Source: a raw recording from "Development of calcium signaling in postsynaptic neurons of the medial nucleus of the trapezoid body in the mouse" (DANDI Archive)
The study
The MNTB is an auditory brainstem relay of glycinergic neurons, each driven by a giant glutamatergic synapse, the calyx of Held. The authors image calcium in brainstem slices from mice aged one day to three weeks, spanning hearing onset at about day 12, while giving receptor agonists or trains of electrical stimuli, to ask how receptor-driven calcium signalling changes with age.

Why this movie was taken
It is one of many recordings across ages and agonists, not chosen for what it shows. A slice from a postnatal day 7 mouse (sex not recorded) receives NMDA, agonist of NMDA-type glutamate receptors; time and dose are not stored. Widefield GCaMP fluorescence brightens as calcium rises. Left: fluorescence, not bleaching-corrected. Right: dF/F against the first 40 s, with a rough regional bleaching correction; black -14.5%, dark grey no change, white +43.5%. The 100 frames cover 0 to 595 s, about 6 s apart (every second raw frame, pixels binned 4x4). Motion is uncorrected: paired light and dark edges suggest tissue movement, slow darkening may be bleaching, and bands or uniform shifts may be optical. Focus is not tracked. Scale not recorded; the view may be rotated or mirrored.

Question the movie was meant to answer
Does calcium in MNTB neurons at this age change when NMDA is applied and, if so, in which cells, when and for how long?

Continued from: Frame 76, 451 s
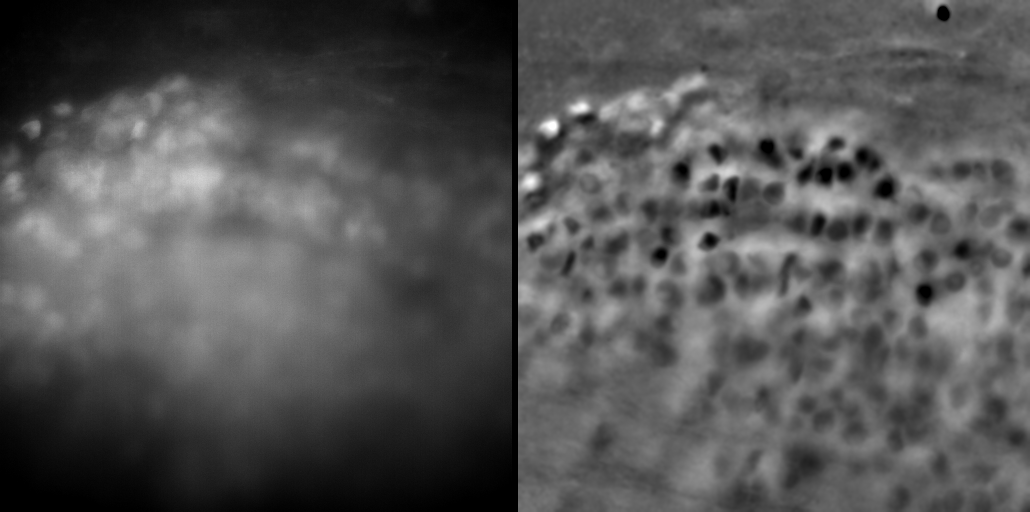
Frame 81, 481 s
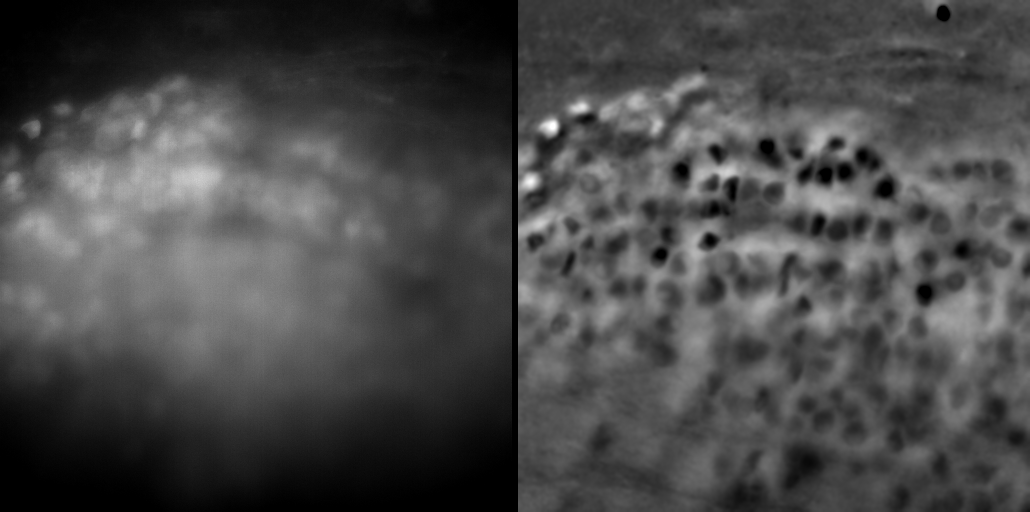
The MNTB continues its even fading, and no neuron or group responds anew. Through 475 s the somata and the deep field lose fluorescence at about the same rate as before, while the tissue outside the nucleus changes little. By 481 s everything darkens together, including the tissue outside, while cell outlines and edge pairs hold their places. A dimming shared with tissue that showed little response is probably optical, like the step at 331 s, and cannot be credited to neurons clearing calcium.

The spaces between rows remain lighter than the surround in dF/F. Slow extrusion against residual NMDA-receptor entry could sustain raised calcium this long, but drift had begun to lighten the same spaces before any response, and the deep field is now clearly dimmer than at the start in the raw fluorescence. Whether calcium is still raised stays uncertain, and these frames give no time for a return to rest.

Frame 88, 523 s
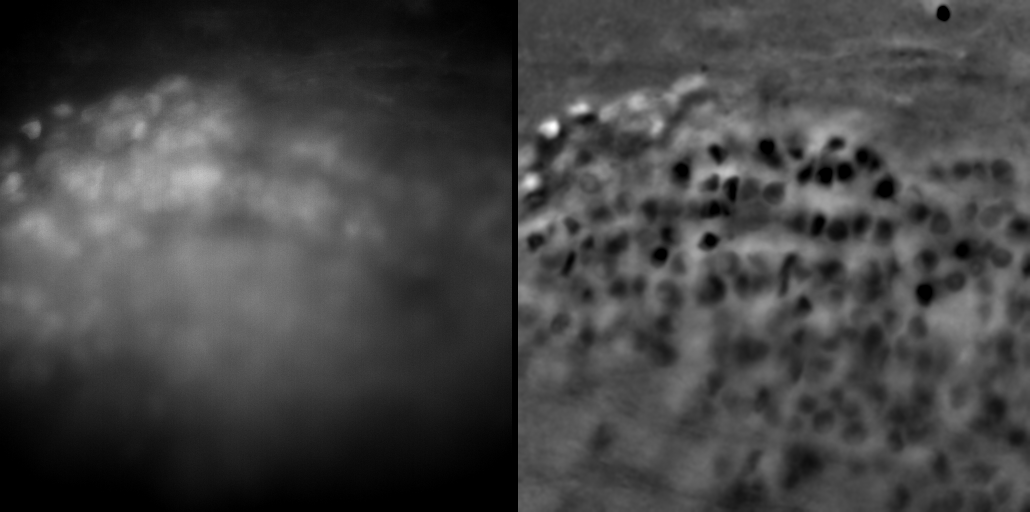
The MNTB keeps fading evenly, with no new NMDA response. Between 481 and 523 s the deep field and the central rows lose fluorescence at the pace seen since about 355 s, and in dF/F the spaces between deep somata and at the far end grey slightly more than the somata do. The tissue outside the nucleus recovers from its brief dip by 487 s and then changes little, so the loss sits mainly in the nucleus.

Pumps and exchangers slightly outpacing remaining NMDA-receptor entry would act there, but residual bleaching would also be strongest where the indicator glows most. The steady, straight course fits bleaching or slow defocus at least as well as calcium clearance, which would be expected to slow as calcium approaches rest. The fall is small per frame but consistent, so it is not flicker.

A slight slide occurs near 515 s and may account for a few somata at the far edge looking darker. No neuron falls or brightens abruptly, and the frames still give no end time for the response.

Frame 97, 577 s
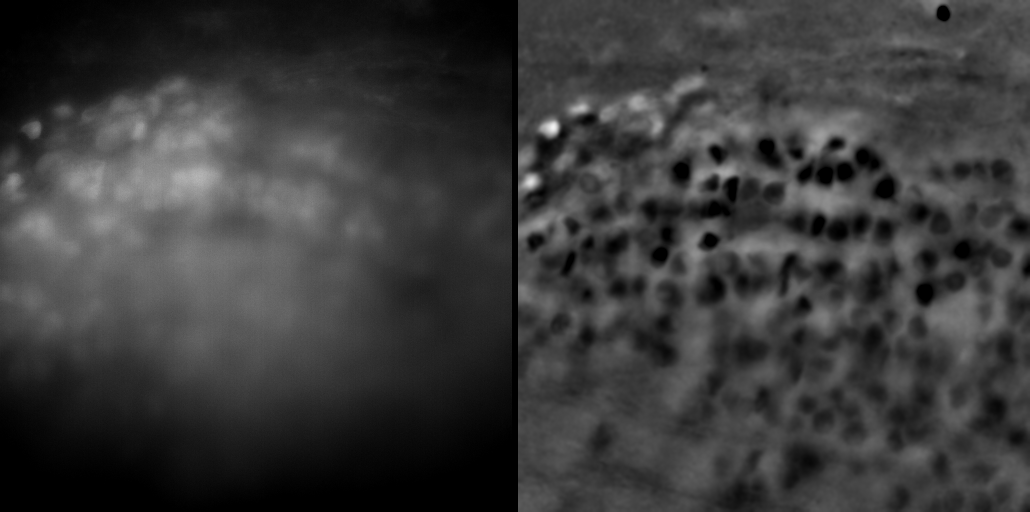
The MNTB still fades slowly, with no new NMDA response and no clear sign of what its calcium is doing. Between 523 and 577 s the deep field and the rows dim at a similar pace in the raw fluorescence. In dF/F the deep somata, the spaces between them and the cell-poor tissue beside them grey together by about 3%, and the tissue on the opposite side of the nucleus greys by about 2%. Somata and edge pairs stay fixed, so drift contributes little.

Slow extrusion outpacing residual NMDA-receptor entry could add to this loss. However, calcium clearance should be strongest in the neurons, and the greying favours neither somata over spaces nor nucleus over cell-poor tissue. Scattered light from deeper cells could blur that difference, but residual bleaching explains it at least as well. The corrected dF/F is also set to end near zero in each region, so nearing zero now does not show that calcium has returned to rest.

No soma recovers or responds on its own.

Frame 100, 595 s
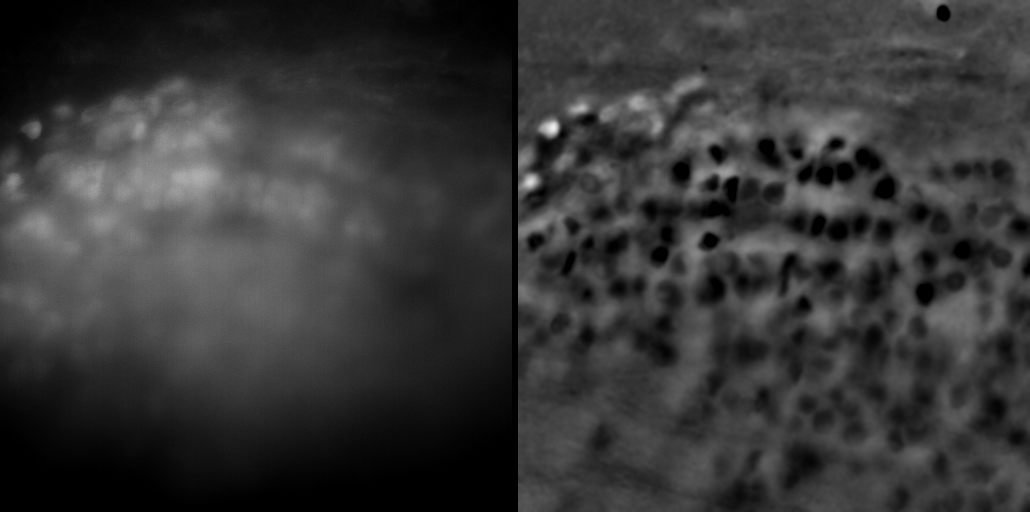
The MNTB shows no new NMDA response as the recording ends. Between 577 and 595 s the somata, the spaces between them and the cell-poor tissue beside the deep field darken very slightly together in dF/F. The tissue on the opposite side also darkens a little, and cell outlines and edge pairs stay fixed. Neurons clearing calcium should darken more than their surroundings, so a small light change or residual bleaching explains this at least as well.

Over the whole movie, NMDA probably raised calcium in many MNTB neurons: in a few flank cells by 168 s, across the upper flank by 174 s, and in much of the nucleus to a peak at about 222 to 240 s, as expected if functional NMDA receptors are present at P7. The nucleus held a sagging plateau to about 282 s and then fell quickly to 301 s, the one phase that looks like recovery. Which somata responded and how strongly is only partly clear, because drift left many below their baseline. The later slow fading is too entangled with defocus and bleaching to show when calcium reached rest.

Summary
MNTB principal neurons relay auditory signals: each receives glutamate from a calyx of Held and inhibits its targets with glycine. Bath NMDA bypasses that transmission. It can admit calcium through NMDA receptors and, by depolarising the cells, through voltage-gated channels, until pumps, exchangers and buffers offset the entry.

From about 36 s, during baseline, the slice drifted in depth and sideways, darkening many somata without any calcium change. By 168 s about ten scattered somata, mostly near one end of the upper flank, brightened above their neighbours under a broad, partly optical lightening. By 174 s the upper flank had joined, in a step that also contained a slide. The rise spread through the rows and then the deep field to 204 s, surged between 204 and 216 s across the nucleus, and peaked at about 222 to 240 s.

A slowly sagging plateau lasted to about 282 s. The nucleus then dimmed quickly to 301 s, while the tissue outside brightened slightly after its dip at 288 s, which probably marks falling calcium. A slower fall followed. The later even fading fits bleaching and defocus at least as well as clearance. No second response followed.

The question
Calcium probably rises when NMDA acts. The nucleus brightens in raw fluorescence and dF/F, far more than the tissue outside, and through the 204 to 216 s surge the slice hardly moves. The application time is unknown, so the latency cannot be given. Other slices given NMDA brighten over similar minutes (two at P7, one at P14, from about 160 to 185 s), whereas one at P21 shows no such rise, which supports a drug effect.

First responders can be placed individually in the upper flank (168 s). About half of some hundred traceable somata end up brighter than their immediate surroundings by 210 to 222 s. Dark somata cannot be called non-responders, and some bright ones entered focus. The high phase lasts about two minutes, from onset to about 282 s, followed by a quick partial fall by 301 s. When calcium reached rest is unresolved, because the corrected dF/F is set to end near zero and the deep field fades below its starting brightness.

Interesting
1. The rise came in two phases, one at about 168 to 186 s in the upper flank, rows and far end, and a second at 204 to 216 s that carried most of the deep field. Drug diffusion, regional differences in NMDA receptors, or depolarisation relieving magnesium block could explain this. Confidence is moderate for the two phases and low for the cause. Reversing the perfusion direction, co-applying a tracer dye and repeating in low magnesium would separate these.

2. The fall from 282 to 301 s was about five times faster than the sag before it and shared across the nucleus. Drug washout would fit; desensitisation is an alternative. Confidence is moderate that it reflects calcium. Recording the perfusion times and using focus-locked imaging with a calcium-insensitive reference would test it.

3. After about 355 s the nucleus faded several times faster than before NMDA, and the deep field fell below its starting brightness. Defocus, faster bleaching or loss of indicator from stressed immature neurons could contribute. Confidence in the cause is low. A drug-free recording of equal length, a viability dye and an NMDA-receptor blocker would help.

